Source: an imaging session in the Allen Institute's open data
# Layer 6 feedback neurons in a mouse that hardly stopped running

The neurons that carry signals from visual cortex back to the thalamus have a reputation for silence. Under anaesthesia they fire about one spike every ten seconds, and repeated showings of a stimulus may draw only one or two spikes from them (Vélez-Fort et al., 2014, PMC4175007). In the mouse described here, which ran about a kilometre while it was imaged for an hour, nine in ten of the detected cells answered moving stripes. Most answered stripes of only 5% contrast.

The cells differed widely in the speed of motion they preferred, and that preference predicted two other things about them. When the mouse ran faster, the cells that preferred slow motion gained, while those that preferred fast motion lost some of their response to slow stripes. When fast, high-contrast motion became common on the screen, the fast cells lost a third or more of their response to an unchanged slow stimulus, and the slow cells were largely spared. The feedback that cortex sends to the thalamus therefore seems to change its mix with what the animal is doing and what it has lately seen.

## The circuit and the experiment

Signals from the retina reach primary visual cortex through the lateral geniculate nucleus of the thalamus. Corticothalamic neurons in layer 6 send axons back the other way. Work in slices shows that they excite the thalamic relay cells and also the inhibitory reticular neurons that restrain those relay cells. Both synapses strengthen during repeated firing, those on relay cells about twice as much (Jurgens et al., 2012, PMC3447820). Within cortex the neurons recruit inhibitory cells that suppress the other layers (Bortone et al., 2014, PMC4068343). Which of these neurons fire, and for how long, thus helps set the gain of early vision.

In this female mouse, nearly seven months old, the Ntsr1 genetic line placed the calcium sensor jGCaMP8s in corticothalamic neurons. A two-photon microscope followed 315 cell bodies in a patch of primary visual cortex 400 µm wide, at nominal depths of 398, 439 and 479 µm. That is shallow for layer 6, so the cells' identity rests on the genetic line. They were scattered at the first depth and crowded at the other two, as expected at the top of the layer. Responses below are percentage changes in fluorescence relative to blank trials.

The mouse had no task. It watched gratings drift in eight directions, each for two seconds, with one second of grey between them. In one kind of block the gratings drifted at 1 cycle per second (Hz) and varied in contrast from 5 to 80%. In the other, contrast stayed at 80% and the drift rate varied from 1 to 15 Hz, or 25 to 375 degrees per second. Stripe width never changed, so speed here also means flicker rate. Each block lasted 14 minutes. The pair was shown twice, with six minutes of grey in the middle. The mouse was moving 99% of the time, at a median 25 cm/s, so nothing here describes the circuit at rest.

## 1. Nearly every cell responds, but each to very little

Of the 315 cells, 283 (90%) were driven: the grating they liked best in one half of the session also excited them in the other. Chance would give about five such cells. Their median response was 49%, though only 23% at the greatest depth, probably for optical reasons. Subtracting the whole signal of the neuropil, the mesh of labelled fibres around each cell, still left 264 driven cells.

Most cells were narrowly tuned. Turning the grating 45° from the preferred direction cut the median response to just over a quarter, and turning it 90° cut it to 7%. Reversing the motion left 59%, so most cells cared more about the orientation of the stripes than about which way they moved. Many cells rose and fell as each slow stripe passed, as cells with separate light-preferring and dark-preferring regions do.

These preferences held. Between the two half hours, 239 of the 283 cells (84%) kept exactly the same best direction, and 16 more kept the orientation but swapped direction. The population identified the direction on 99% of held-out trials, against a chance level of 12.5%. At high contrast twenty random cells reached 92%, and the whole population reached 73% from one instant about 100 ms after onset.

This partly squares with the cells' quiet reputation. During the long grey period, 62% of the 219 most responsive cells never averaged half of their best visual response over a full second. They seem to fire little until the right stripes appear. Running and a sensitive sensor probably both help to reveal so many of them. Wholly silent cells can escape detection, however, so 90% may overstate the true share.

## 2. The cells range from slow to very fast

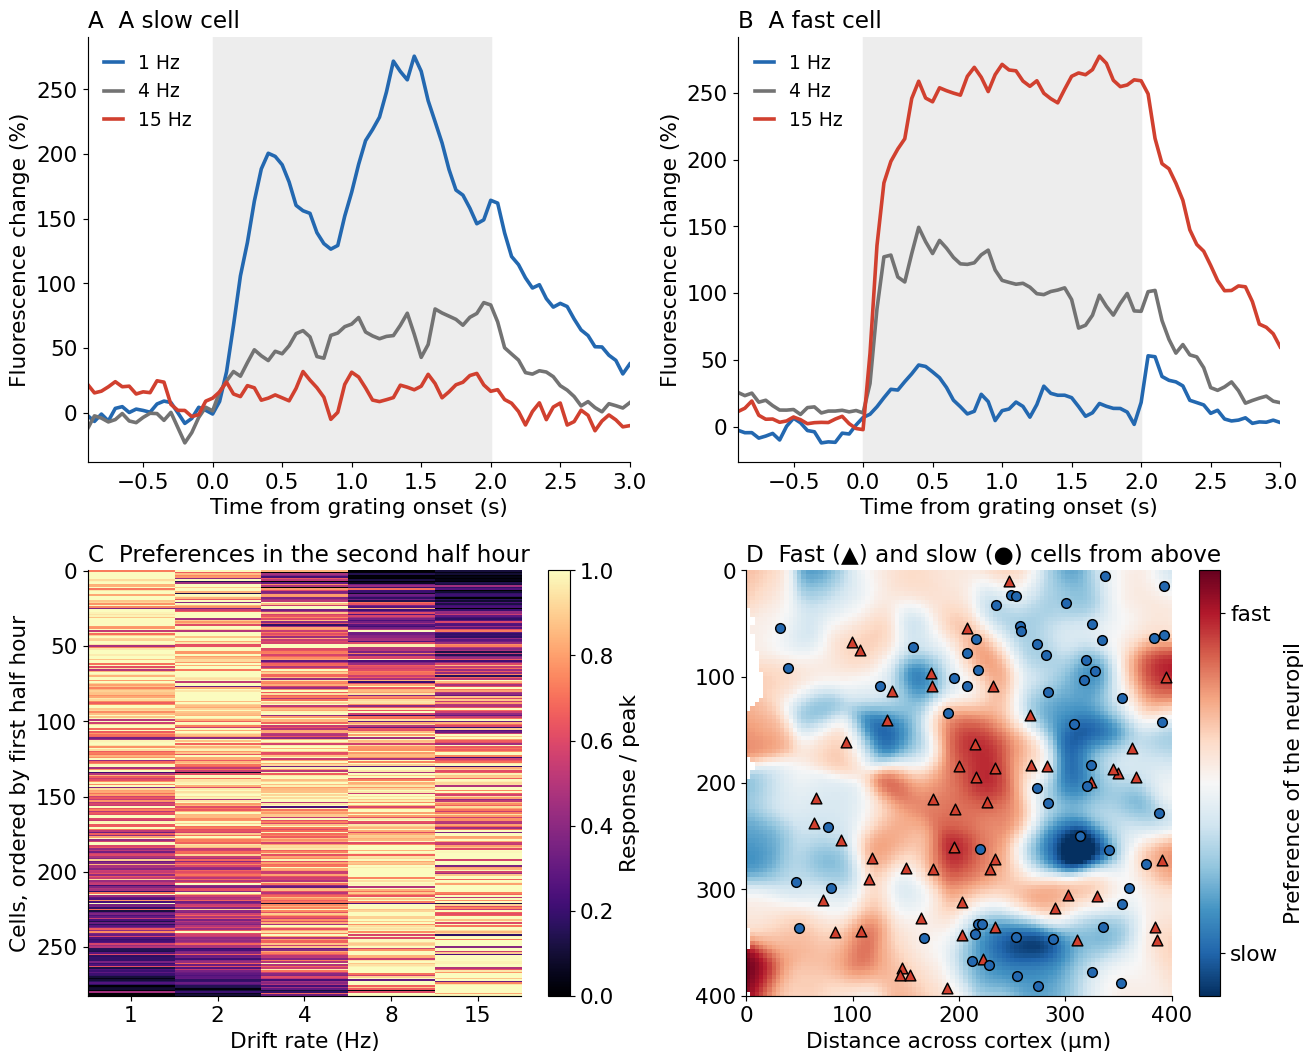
Panels A and B show the two extremes, with the grating period shaded. The slow cell gave 180% at 1 Hz, with one peak for each passing stripe, and only 18% at 15 Hz. The fast cell gave 20% at 1 Hz and 249% at 15 Hz.

The best rate was 1 Hz for 73 driven cells, 2 Hz for 58, 4 Hz for 34, 8 Hz for 61 and 15 Hz for 57. Thus 42% preferred 8 Hz or more, and a fifth peaked at the fastest rate tested. That is fast for mouse visual cortex, where electrical recordings put the median preference near 2.8 Hz, against 3 to 4 Hz in the thalamus (Camillo et al., 2020, PMC7477338). The comparison is loose, since the methods and the animals' states differ.

I call a cell fast if it responded at least twice as much to 8–15 Hz as to 1–2 Hz, and slow if the reverse held. There were 55 fast cells and 59 slow cells, and both kinds occurred at all three depths. They are the ends of a continuum, and most cells between them were broadly tuned for rate. A cell's place on that continuum was stable, with a correlation of 0.88 between half hours (panel C). Orientation was largely independent of rate: of 183 cells that responded well to both slow and fast drift, 162 preferred the same orientation for both.

A plausible mechanism is that each cell draws a different mixture of sluggish and brisk inputs, all aligned to one orientation. This session cannot show where those inputs come from.

## 3. Fast and slow cells are mostly intermingled

Cells within 80 µm of one another had only slightly similar speed preferences, with correlations of 0.06 to 0.08. That exceeded shuffled maps, survived full subtraction of the neuropil and held for pairs at different depths. About half of it reflected a gentle gradient across the field, however, and it was not detectable among the most strongly responding cells. Preferred orientation showed no clustering at all.

The neuropil looked more orderly. Seen from above, it broke into fast and slow patches roughly 100 µm across (panel D), which lined up across depths and repeated between half hours with a correlation of 0.86. But it formed equally repeatable patches of the same size for orientation, which did not cluster among the cell bodies. Blurred light from a few strongly tuned cells and their dendrites could paint both patterns, so the patches alone are not evidence of modules. Neighbouring cells probably select their inputs largely independently.

## 4. Faster running favours the slow cells

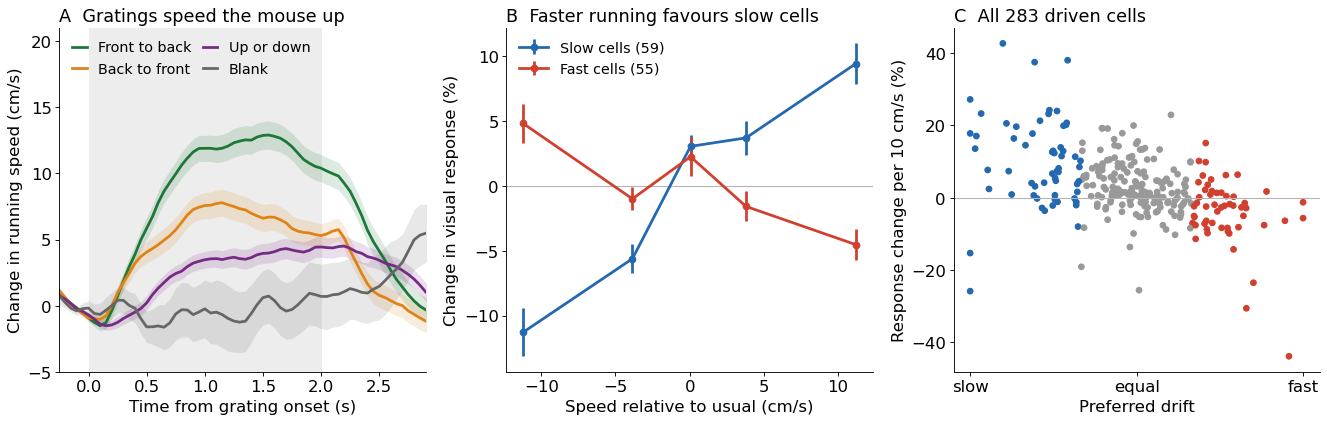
The gratings changed the mouse's pace (panel A). It sped up by 11 cm/s for front-to-back motion, the direction in which the world flows during forward running. It gained 6 cm/s for back-to-front motion, 3 cm/s for upward or downward motion and nothing on blank trials. Even 5% contrast produced a front-to-back gain of 10 cm/s, although that estimate rests on 15 trials. Layer 6 had no clear overall bias for front-to-back over back-to-front motion. Running also cannot explain the cells' direction tuning, since it identified the direction on only 16% of trials.

Across repeats of the same grating, average activity in layer 6 was unrelated to running speed, with a correlation of 0.00. That average hid opposite effects (panels B and C). For each extra 10 cm/s, the median slow cell's response to its effective gratings grew by 8% of its usual size, and the median fast cell's shrank by 2 to 3%. Responses rose with speed in 47 of the 59 slow cells and fell in 37 of the 55 fast cells. Across all driven cells, preference for fast drift and benefit from running had a rank correlation of −0.49. None of 212 time-shifted versions of the running record produced a relation as strong.

The relation appeared in all four blocks, at each depth, with or without neuropil subtraction, and after allowing for a cell's brightness, position and preferred direction. Movement of the brain is an unlikely cause, because it should not sort intermingled cells by their visual preference. The effect is nevertheless small. In the median cell the stimulus explained 74% of the variation in response across trials, and running speed well under 1%.

Favouring slow cells did not mean muting fast motion. Per 10 cm/s, the fast cells lost about 10% of their response to 1 Hz gratings but almost none of their response to 8–15 Hz. The whole population's response to 8–15 Hz grew by 3%. That is compatible with the thalamus, where running enhances responses to high drift rates compared with standing still (Aydın et al., 2018, PMC6242985). Direction mattered too: cells preferring roughly front-to-back motion gained 6%, against 1% for those preferring the reverse.

One candidate mechanism is acetylcholine, which both excites and inhibits layer 6 neurons in auditory cortex through different receptors (2026 study, PMC12825313). Slow and fast cells might carry different mixtures of them. That is a guess. Pupil size and eye position were not available, so running may stand in for arousal or for a change in the image on the retina.

## 5. Fast cells answer slow stripes less when fast, strong motion is common

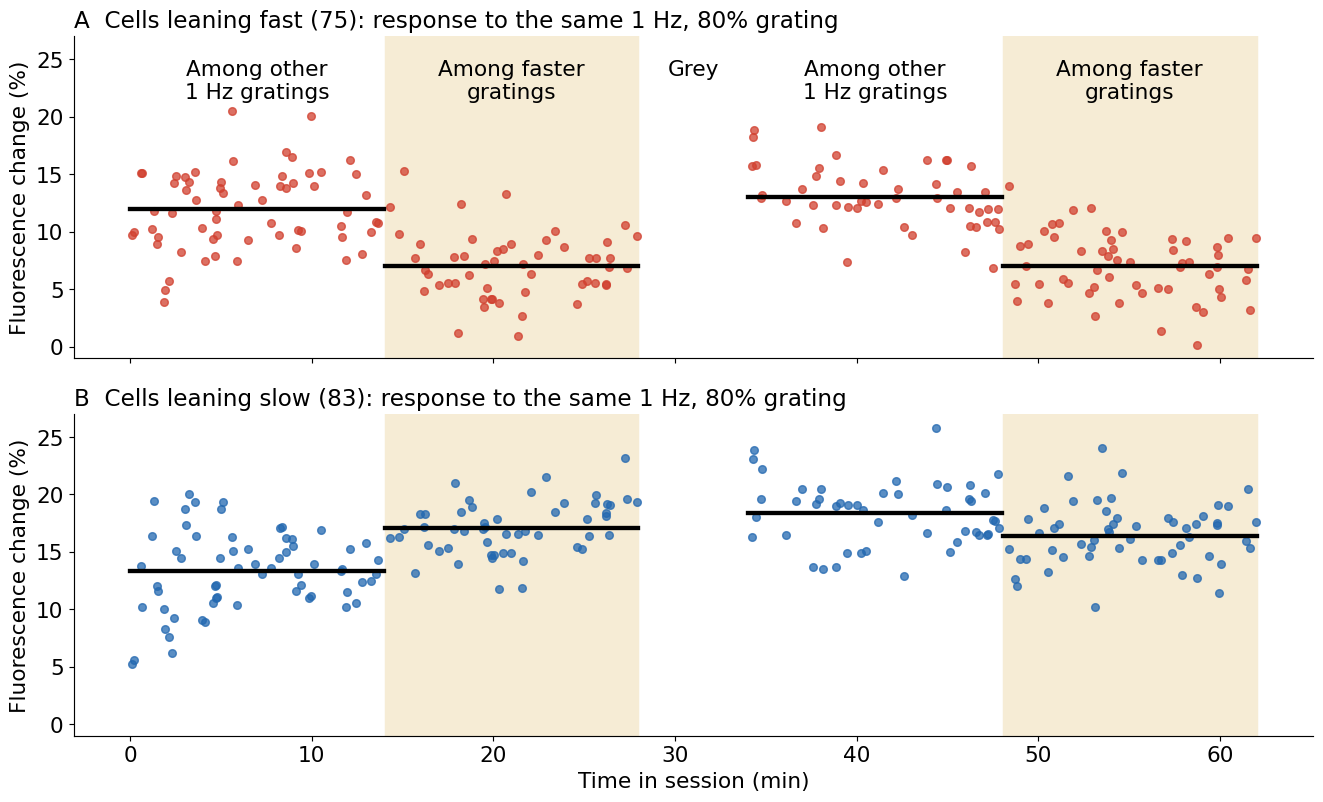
One stimulus, the 1 Hz grating at 80% contrast, appeared in both kinds of block. Each dot in the figure is one showing of it, and the black bars are block averages. For this comparison the cells were sorted without using that stimulus, by whether they favoured 8–15 Hz or 2 Hz by at least half as much again.

Averaged over all directions, the 75 cells leaning fast gave 12.0% in the first block, 7.0% among the faster gratings, 13.2% after the grey period, and 7.1% among the faster gratings again. That is a loss of 44%, and 64 of the 75 cells showed a loss. It was a third at their preferred directions, and also a third without neuropil correction. Cells leaning neither way lost 26%. The 83 cells leaning slow gave 13.1, 17.1, 18.5 and 16.4%, rising at the first switch to faster gratings and falling by a tenth at the second.

Fading of the sensor cannot explain a loss that reverses, and the focus drifted by no more than 3 µm. Running explains little. The mouse ran at 24, 23, 31 and 36 cm/s during this stimulus in the four blocks, and allowing for that still left a loss of 41%.

The probable mechanism is adaptation in proportion to use. The fast blocks also had higher average contrast, 80% against about 30%, so speed and contrast cannot be separated as causes. Together they doubled the average activity of the fast-leaning cells and left that of the slow-leaning cells unchanged. Single trials point the same way: an effective grating lowered a cell's response by 2 to 4% when it had come 9 to 21 seconds earlier. Such small debts could add up over a block, either in the cell itself or at its input synapses.

This reading rests on two transitions in a fixed order. The second decline seems to begin a minute or two before the block changed, so internal state may contribute. Under a stricter sorting, using only the opposite half hour, the link between fast preference and loss was strong in the first half and weak in the second.

## 6. Faint gratings give a slow but accurate signal

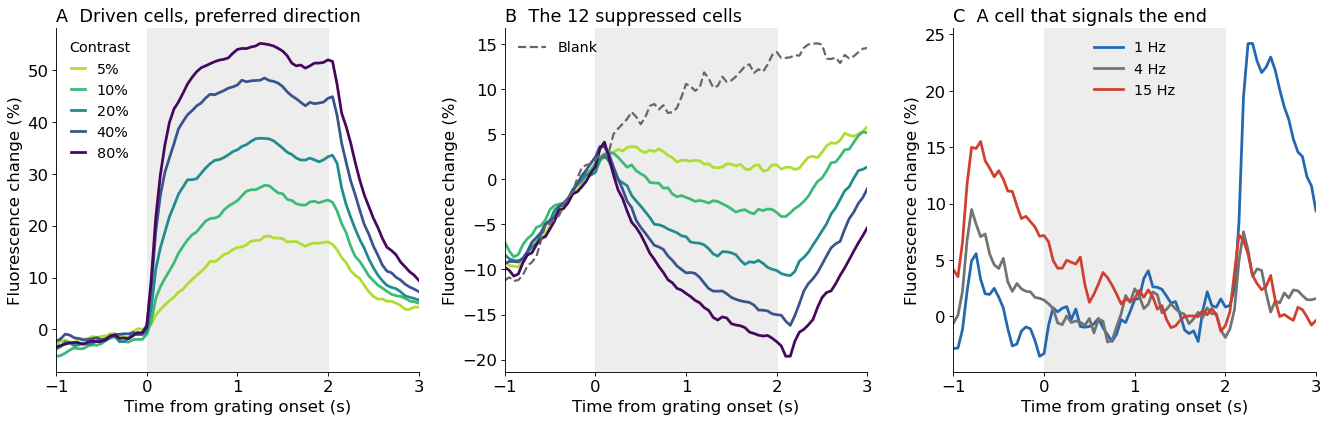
At 5% contrast, 211 of the 283 driven cells (75%) already responded to their preferred direction. The median response was 29% of that at the highest contrast, and it grew by a roughly equal step with each doubling up to 40% contrast (panel A). The population identified the direction of these faintest gratings on 89% of held-out trials.

What faintness cost was time. The average response reached half its peak in about 0.15 s at 80% contrast and 0.45 s at 5%. Weak input probably takes longer to bring the cells and their surrounding network to threshold. Once there, they stayed active for the full two seconds. Given the strengthening synapses described above, sustained firing of this kind should be well suited to influencing relay cells, although the thalamus was not recorded.

An earlier survey with the same gratings found that layer 6 cells almost all prefer high contrast (Millman et al., 2020, PMC7591255). These cells agree, since 87% peaked at 40 or 80%. Preferring strong stimuli evidently does not make them blind to weak ones.

## 7. A few cells signal that nothing is there

Twelve cells (4%) did the opposite of their neighbours (panel B). Their activity climbed whenever the screen was grey and fell when a grating appeared. They dimmed even before any neuropil correction, so subtraction did not create the effect. The count is approximate: eight were clear-cut, and the usual correction raises the number to 20.

They were as sensitive as the driven cells. Their signal lay 7% below the blank level at 5% contrast and about 20% below it at 80%. Yet they ignored the features that mattered to their neighbours. Ten of the twelve were suppressed by all eight directions, and the group's suppression was 15 to 16% at every drift rate. Running speed did not account for it. The likely source is inhibition that pools many differently tuned cells, perhaps including the corticothalamic cells next door. Input from retinal and thalamic cells that are themselves suppressed by contrast is another possibility.

A few other cells were stranger. One responded when a grating ended, jumping by 21% after 1 Hz drift but by only 4% after 4 or 15 Hz (panel C). It may be rebounding from inhibition, or responding to the afterimage that slow stripes leave. Its response shrank from 33% to 9% between half hours. Four to ten cells, depending on neuropil correction, clearly preferred intermediate contrast in both half hours; one gave 54% at 20% contrast and only 17% at 80%, as if inhibition overtook its excitation. One cell changed its preferred direction by 135° between slow and fast drift in both half hours, though two overlapping cells could mimic that.

## What this suggests about the feedback

In this one running mouse, upper layer 6 held a precise and sensitive description of the moving pattern. What each cell preferred stayed nearly fixed for the hour. How strongly it responded shifted with running and with recent stimulation, and both shifts depended on its preferred speed.

Both shifts weakened the fast cells' response to slow drift. Running left their response to fast drift intact; whether adaptation did too is unknown, since fast gratings appeared in only one kind of block. In natural life running and fast motion occur together, because running makes the world stream past. My guess is that the circuit then reserves its fast cells for fast motion and leaves slow motion to the others. Testing that would take recordings of the same cells at rest, with the eyes tracked and the thalamus recorded alongside them.

